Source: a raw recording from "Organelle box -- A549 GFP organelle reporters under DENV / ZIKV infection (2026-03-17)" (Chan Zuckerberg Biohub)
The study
Live A549 human lung adenocarcinoma cells, each well carrying one GFP-tagged organelle marker, were imaged in 3D every 6 h on a spinning-disk confocal in Dengue-infected, Zika-infected and two uninfected wells. The collection sets organelle reporters beside label-free phase across these conditions.

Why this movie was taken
It is one of 18 uninfected control fields with this marker (wells A3 and B3); this one is from well B3. It was not chosen for any event and may be uneventful. Left panel: GFP-tagged ACTB, a marker for the actin cytoskeleton, as a maximum projection that may not span the full cell depth, shown at gamma 0.7 with fixed contrast; the brightest parts can saturate. Right panel: label-free phase of the same field, one plane, reconstructed from brightfield. Scale 0.353 µm per pixel. Five frames, at 0, 6, 12, 18 and 24 h after the first; no virus was added to this well. Cells can move, divide or detach unseen between frames. Bleaching, drift and focus are uncorrected. Fields of one well may overlap and are not independent replicates.

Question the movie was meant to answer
Without virus, what happens over 24 h to the cells' number, shape, position and GFP-ACTB signal, as a baseline for the infected wells?

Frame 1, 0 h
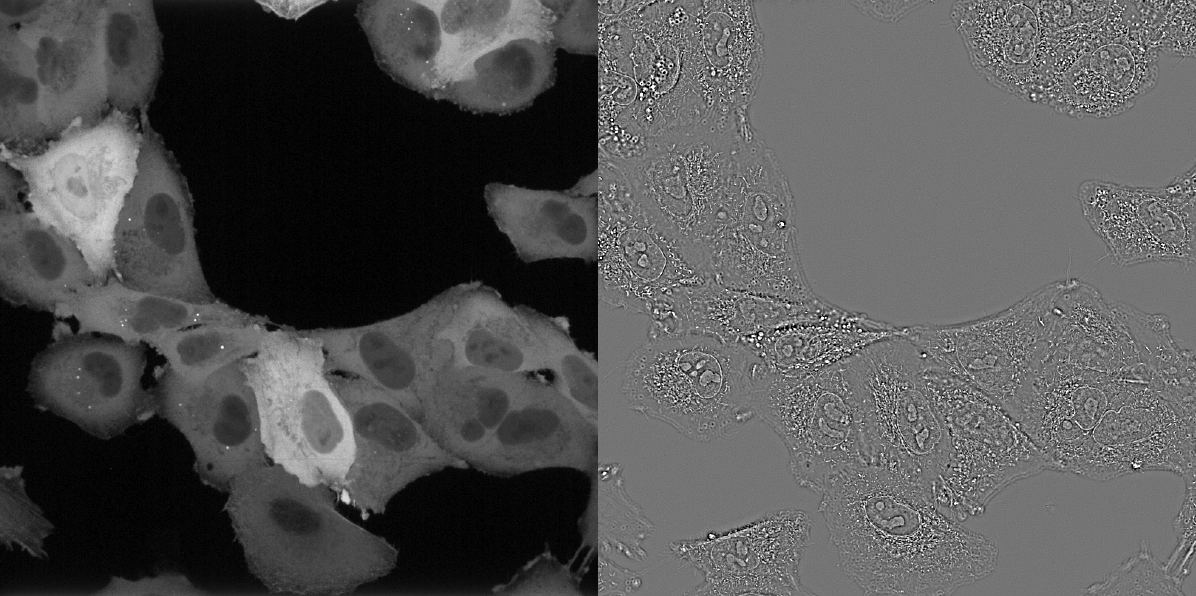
These A549 cells are spread epithelial cells that crawl and divide on the dish, joined in loose islands with open substrate still to fill. Their β-actin cycles between soluble monomers and filaments. Filaments push the edge forward, support cell contacts and, with myosin, generate tension; in other work, the same pool forms the cortex that rounds cells for mitosis. GFP-ACTB reports both forms, so diffuse signal is not a direct readout of filaments. With no virus added, the series tests how much growth, movement and reporter drift occur anyway.

At the start the population looks healthy and in interphase: cells lie flat, phase shows intact nuclei with nucleoli, and none is clearly rounded for division or blebbing. Most GFP-ACTB is a cytoplasmic haze that is weaker in nuclei, probably largely monomer and unresolved mesh, with ruffled or spiky free edges and brighter patches at some borders. Cells bridging the gap have smooth, concave edges, suggesting tension. Small bright puncta in several cells could be actin-rich vesicles or reporter aggregates. Expression varies widely: a few cells far outshine their neighbours, while one cell at the lower edge, plain in phase, has almost no GFP. Cell-to-cell brightness therefore probably reflects reporter level more than actin state.

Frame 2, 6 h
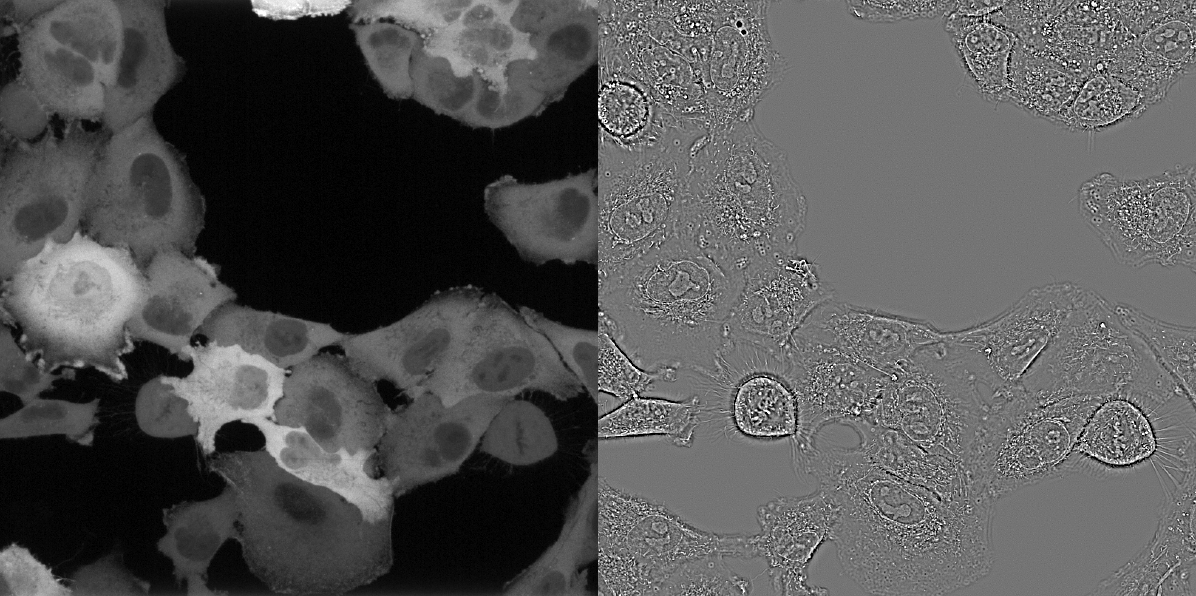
Without virus, the population is cycling and moving. At least two cells, one beside the bright pair in the lower cluster and one at its free margin, have rounded up with a dark bar of GFP exclusion across the middle, also seen in phase in the marginal cell. This is consistent with aligned chromosomes near metaphase. A third, at the left edge, is round in phase. Thin retraction fibres radiate from the first two; in other work such actin-containing tethers hold a mitotic cell to its old footprint while cortical actomyosin rounds it. The first may be the spread cell that lay just beside it at 0 h.

The very bright cell in the lower cluster is now two similarly bright cells, so it probably divided unseen and shared its reporter. The other bright cell on the left has moved about a cell length, become rounder, and extends GFP-ACTB-rich ruffles toward open substrate. Neighbours have rearranged and a hole has opened within the cluster, while diffuse GFP-ACTB remains broadly similar and fewer puncta are visible.

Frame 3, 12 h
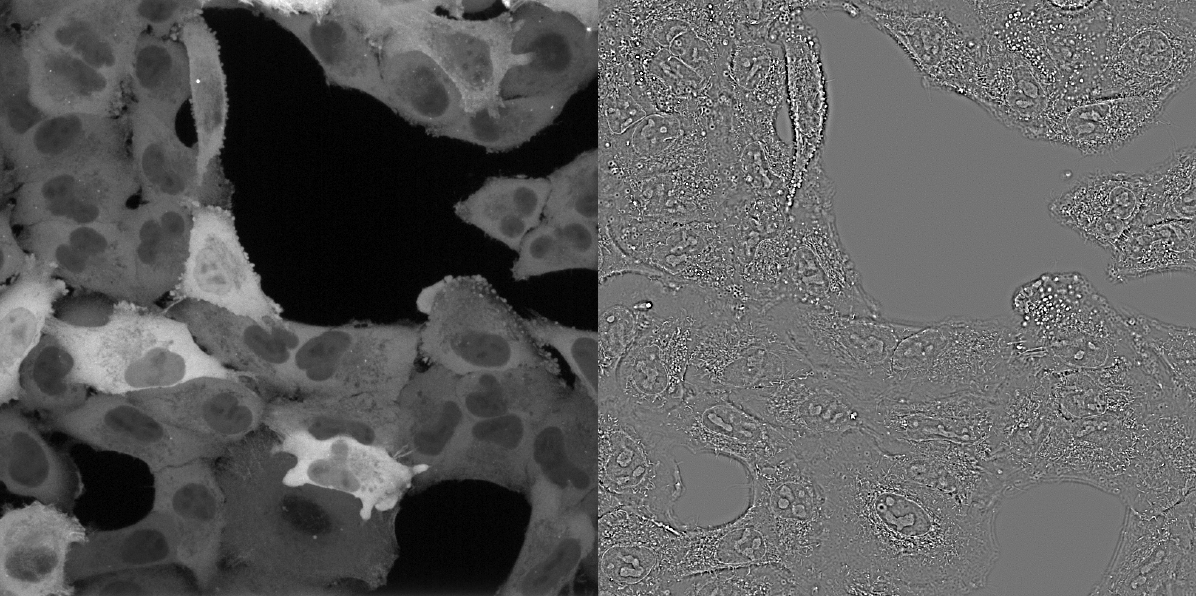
The uninfected cells are finishing divisions and joining into a more continuous sheet. No whole cell in view is clearly rounded for mitosis now. Around the former site of each cell with a likely metaphase plate lie flat cells with intact nuclei, including pairs of similar GFP-ACTB level that are plausibly daughters, although both divisions and respreading fell between frames. Mitotic exit normally relaxes the rounded cortex and lets cells re-adhere.

Spreading, movement and added cells have raised the GFP-positive area from about 58 to 76% of the field. The hole within the lower cluster has shut, the left-hand gap has shrunk about fivefold to a small enclosed hole, and the largest opening has lost roughly 30% of its visible area. Remaining borders are mostly smooth and concave, consistent with tension along joined cells. The broad, weakly GFP-positive cell below the lower cluster has barely moved.

The large round bright cell is gone, but it was unusual in having nearly as much GFP in its nucleus as in its cytoplasm. Two bright cells, at the gap margin and the left edge, now share that trait, so it probably divided too.

One cell at the upper margin of the right-hand cluster carries a vesicle-filled, bulging lobe, possibly local blebbing or early injury. Diffuse GFP-ACTB elsewhere remains broadly similar, so the rearrangement does not require a change in reporter level.

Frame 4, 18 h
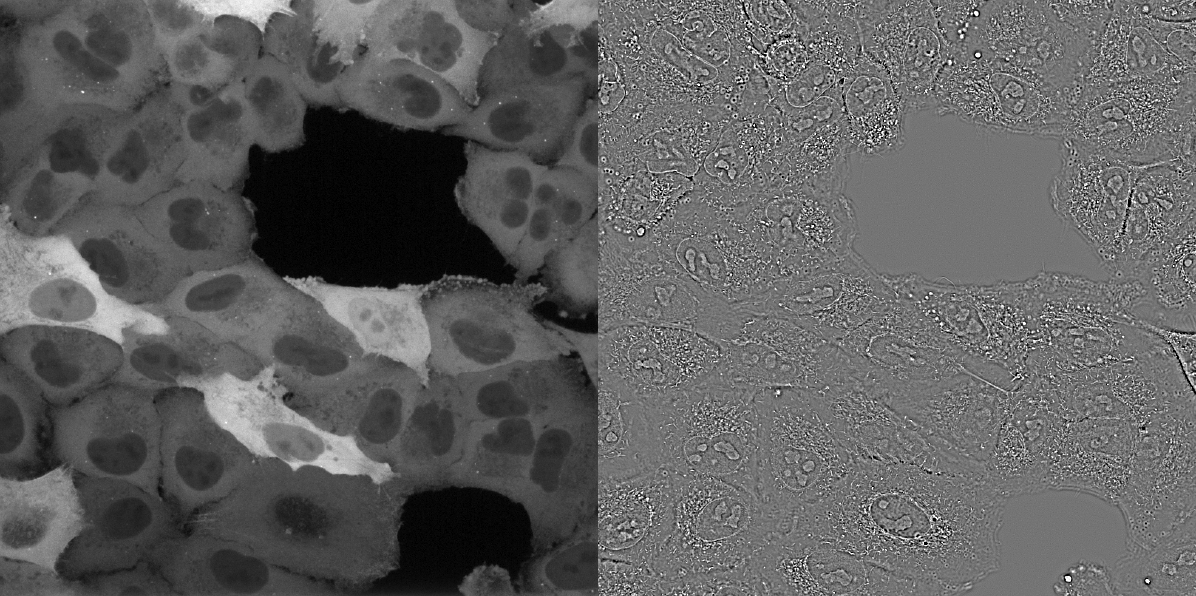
The uninfected sheet is closing its largest opening. Cells have advanced most from the upper side, by up to about 35 µm, while the lower margin has moved up by some 14 µm and the right-hand cells have joined their neighbours, so the gap is now an enclosed hole of about half its former visible area; the lower-left hole has filled too. Both crawling and cell spreading probably contribute, and highly expressing cells newly visible at the upper edge suggest some entered from outside the field. The opening beside the broad, low-expressing cell has shrunk only slightly, although a ruffled, vesicle-rich edge now enters it from the lower field border. Closure is therefore local rather than uniform.

Highly expressing cells remain mobile within the sheet. One near that low-expressing cell has probably withdrawn its blunt lobes and elongated between neighbours. The one at the gap margin, still marked by its GFP-rich nucleus, has apparently moved along it by about 60 µm. This implies that contacts are being remodelled rather than locking cells in place.

The vesicle-filled lobe is gone and a flat cell with an intact nucleus occupies its site, making progressive injury less likely. No clear metaphase is visible, and ordinary GFP-ACTB levels remain broadly similar.

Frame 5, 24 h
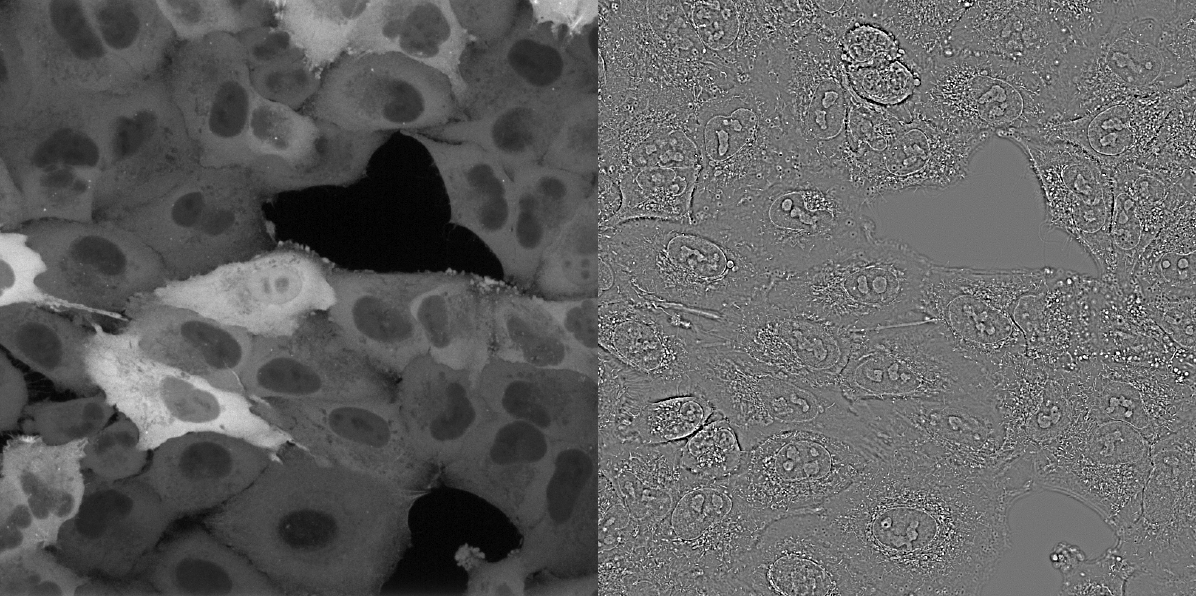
The uninfected population is still dividing and filling space. Phase shows a compact, refractile doublet in the upper cluster, and GFP-ACTB shows two small paired nuclei there, consistent with daughters late in or just after cytokinesis. Another compact pair at lower left may also be recent daughters, though neither division was seen.

Cells have pushed into the largest opening mainly from its upper and left sides, roughly halving it again, while the right margin advanced little along most of its length; smooth, concave borders suggest tension alongside crawling. The opening beside the broad, low-expressing cell is smaller but persists, and the vesicle-rich edge already there at 18 h is now a ragged lobe, possibly local retraction or injury.

A central band of the sheet has probably slid leftward together. Two highly expressing cells moved about 40 µm, and ordinary neighbours between and beside them appear to have moved about 35 µm the same way, keeping their arrangement; a third bright cell is leaving at the left edge. The broad cell and the upper-right cells shifted only a few micrometres, so whole-field drift cannot explain it. The departing cell leaves a thin GFP-ACTB-rich strand, probably a retraction tail, and small gaps have opened nearby, as expected where moving and stationary cells pull apart.

Across 24 h, this baseline is growth, motility and uneven closure, without widespread rounding or an obvious general change in GFP-ACTB.

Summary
These A549 cells crawl using actin-driven edges, hold together through tensed contacts and round up to divide, so a loose culture becomes a sheet. GFP-ACTB reports total tagged actin, much of it diffuse, and its brightness largely reflects each cell's expression level.

At 0 h flat interphase cells formed islands around large openings. At 6 h at least two rounded cells had metaphase-like bars and retraction fibres, and the brightest lower cell had probably already divided. By 12 h flat cells, including plausible daughter pairs, occupied those sites, the large round bright cell had probably become two, and the left-hand gap had shrunk to a small hole, which was filled by 18 h. A vesicle-filled lobe seen at 12 h was gone at 18 h, when the largest opening had become an enclosed hole. By 24 h that hole was about half as large again, a compact pair suggested another recent division, and a central band of cells, bright and ordinary, had probably slid leftward together. Small new gaps showed that the sheet was still being remodelled. Whether crawling, spreading or added cells contributed most to closure remains unresolved.

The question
Partly answered. Without virus, nuclei rose from about 24 at 0 h to the mid-forties at 24 h by rough count, through division and probably entry from outside; lobed nuclei and edge cells make this approximate. GFP-positive cover was about 55, 58, 76, 87 and 92% of the field at the five times, so net closure was fastest from 6 to 12 h and slowed as space ran out; cells with almost no GFP make cover slightly too low early on. Most cells stayed flat, with rounding mainly at 6 h and compact pairs at 24 h. Neighbours rearranged throughout. Median GFP-ACTB in covered areas changed by less than a tenth, while the brightest cells moved or changed shape. No widespread rounding or detachment appeared, though single losses could be missed. Three other control fields, two from well A3, filled similarly, from 44-61% to 92-95%. Six-hour gaps prevent reliable lineages or division rates, and these controls alone cannot show what infection changes.

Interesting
1. Nuclei at the right gap margin look lobed or double. One cell with an already lobed nucleus at 0 h is replaced by two cells at 12 h, each with two nuclear profiles, which persist at 18 h; by 24 h one pair looks joined like a dumbbell. Lobed nuclei also occur elsewhere in this field and in other controls, so the shape may recur after division or reflect chromosome groups enclosed separately. The shape is fairly clear but the lineage uncertain. Test with a DNA and lamin label imaged every few minutes.

2. From 18 to 24 h bright cells and ordinary neighbours probably moved together by 35-40 µm, about 6 µm per hour, past a broad cell that stayed in place and apparently undivided for 24 h. This looks like a collective stream rather than extra motility in high expressers; in other epithelial sheets, motion is correlated over many cell sizes (PMC7075903). Confidence is moderate, since cells were matched across six hours. Test with a nuclear label every 10 minutes, and check the broad cell with cell-cycle and DNA-content markers.

3. The bright cells fall into two kinds. In the large left-hand cell at 0 and 6 h, two cells at 12 h and the gap-margin cell at 18 and 24 h, nucleoplasmic GFP is about 0.9 to 1.1 times the cytoplasmic level; in the other bright cells it is about 0.45 to 0.7. Nucleoli are dark within these GFP-rich nuclei, so the reporter is relatively excluded from them rather than concentrated there. The trait may be passed to daughters and could reflect more nuclear actin, or free GFP cut from the fusion. Confidence is moderate for the difference and low for its cause. Check single optical sections, a GFP-only control and a blot for cleaved GFP.

